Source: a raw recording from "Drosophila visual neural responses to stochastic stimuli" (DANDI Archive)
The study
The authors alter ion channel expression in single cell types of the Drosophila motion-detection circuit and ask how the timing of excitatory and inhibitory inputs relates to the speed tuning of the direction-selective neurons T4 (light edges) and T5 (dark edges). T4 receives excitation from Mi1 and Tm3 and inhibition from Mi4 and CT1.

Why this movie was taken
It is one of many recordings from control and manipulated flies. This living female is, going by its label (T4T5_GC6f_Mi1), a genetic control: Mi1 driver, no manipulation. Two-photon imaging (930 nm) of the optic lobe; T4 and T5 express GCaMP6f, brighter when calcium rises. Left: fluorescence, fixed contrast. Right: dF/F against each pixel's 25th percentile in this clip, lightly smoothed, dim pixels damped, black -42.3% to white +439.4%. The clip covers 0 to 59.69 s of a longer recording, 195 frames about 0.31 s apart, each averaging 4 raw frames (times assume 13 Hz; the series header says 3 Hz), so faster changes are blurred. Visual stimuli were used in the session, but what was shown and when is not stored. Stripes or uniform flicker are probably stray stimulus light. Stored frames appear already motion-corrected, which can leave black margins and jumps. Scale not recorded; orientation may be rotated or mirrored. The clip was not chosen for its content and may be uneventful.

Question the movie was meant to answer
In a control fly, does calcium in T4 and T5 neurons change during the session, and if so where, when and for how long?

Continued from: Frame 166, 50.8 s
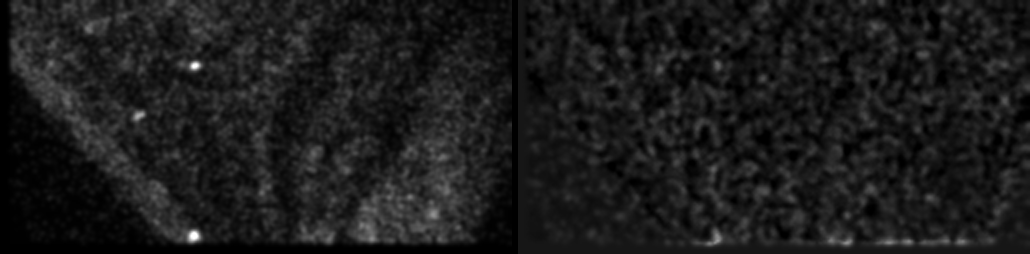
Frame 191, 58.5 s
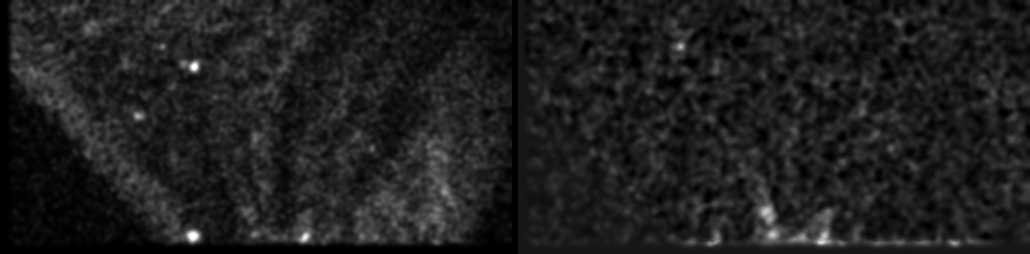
T4 and T5 stay near rest for about five seconds, then calcium rises in arbors on two neuropil bands and afterwards at a cut-off edge. At 56.3 s one band abruptly carries an elongated patch, clear in GCaMP fluorescence as well as dF/F. A more diffuse patch nearer the brightest tissue joins from 56.6 s and is strongest at 57.5 s. Both hold roughly their places instead of travelling, and fade by 58.2 s. At 58.5 s two new patches have risen at the cut-off edge beside the brightest tissue, each close to the end of one band.

The bright reference spots hold their places, so sideways displacement explains neither event. Light outside the tissue begins to climb at about 57 s, so a bright edge may be entering the screen. The first, stationary patches could be columns responding to its appearance or to another part of its path, and the edge patches the start of a moving response; which is right is a guess.

The onset comes about 12 s after the rise at 44.6 s, which supports a repeating stimulus. The border line is probably a motion-correction seam, and a small spot near the paired bright spot suggests slight depth change.

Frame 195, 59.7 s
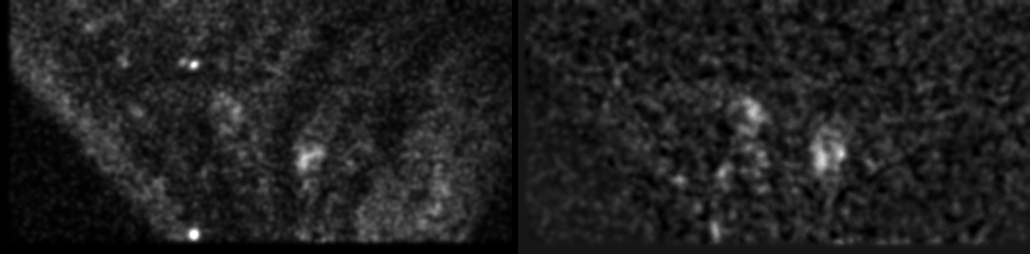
T4/T5 activity now sweeps inward along both neuropil bands together, the clearest paired movement in this clip. From the cut-off edge at 58.5 s, the two patches move step by step to mid-field by 59.7 s, bright in GCaMP fluorescence as well as dF/F, while arbors at the edge fall back within about 0.6 s. They cross roughly a third of the field's height in 1.2 s. Neighbouring columns are probably depolarising in turn, with calcium clearing behind them, and the two bands may be separate layers viewing the same visual location.

Reference spots shift by far less than the patches travel. A brief rise along the margin at 58.8 and 59.1 s accompanies that small tissue movement and clears while the patches continue, so it is not yet a clear response of the margin layer.

The direction matches the sequences that began at 10.2 and 21.2 s and opposes those at 32.6 and 44.6 s. Light outside the tissue is rising, as in the first, so a bright edge driving T4 is the likelier cause. The clip ends with these arbors still active, so their decay is not recorded.

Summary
T4 and T5 neurons compute the direction of moving light and dark edges by comparing excitation and inhibition arriving from neighbouring points. Their lobula plate terminals form topographic maps (PMC5047565), so a moving edge should activate successive columns. GCaMP6f reports calcium entering as these cells depolarise.

Most arbors were quiet at any moment, but five bursts occurred, in which a narrow strip of activity crossed the field. It ran from the edge beside the brightest tissue to the opposite edge at 10.2 to 13.8 s and at 21.2 to 26 s (after a pause at the first edge), then the other way at 32.6 to 37 s and 44.6 to 50 s. From 56.3 s stationary patches came first, then paired patches moved inward from 58.5 s, as in the first two sweeps, and were still active at the end. Stray light outside the tissue roughly doubled during the first and third sweeps, halved during the second and fourth, and was rising in the fifth. Bright and dark edges moving alternately across the screen are the likeliest cause.

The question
Yes. Calcium in T4/T5 very probably changes, in patches that travel along the oblique bands between the cut-off edges. Any one place is raised for about 0.3 to 2 s; each sweep lasts about 3 to 5 s. The strongest evidence is the advance of paired patches in steady tissue at 10.2 to 10.8 s, the decay at 35.4 to 37.8 s, and the paired patches at 59.7 s, against quiet tissue at 7.7 s. In two other control flies, band activity crosses the field at nearly the same times, as expected for a shared stimulus schedule. Brain movement overlaps the first and third sweeps, but the margin layer and fibres stay raised after allowing for it and follow the same order as the bands, so most of that signal is probably activity. The oblique fibres at 22 to 32 s and the line by the margin at 48 s may be depth changes. Stimulus type is inferred from stray light, T4 and T5 carry the same indicator, input timing is not resolved, and no manipulated fly is included.

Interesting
1. The margin layer brightens strongly in the first and third sweeps (12.0 and 33.5 s), when light rises, and not in the second and fourth, when light falls, although the bands respond in all four. Another control fly shows the same contrast in its margin layer. It may be medulla layer M10, where T4 dendrites lie, while the bands hold lobula plate terminals of both T4 and T5 (anatomy in PMC7069908). Confidence is moderate; T4- and T5-specific drivers would test it.

2. Patches on two bands advance together at 10.2 to 11.7 s and 58.5 to 59.7 s. They may be two lobula plate layers viewing the same visual location. I am confident of the paired movement, less of its meaning. Mapping direction preference in each band would test it.

3. Brain movements at 11.1 to 12.9 s and 32.9 to 34.8 s begin during the two completed bright sweeps and were much smaller in the dark ones. The fly might be moving in response to the stimulus. Confidence in a link is low with two cases. Filming behaviour while imaging with a calcium-insensitive red marker would decide, and would also measure any depth change.

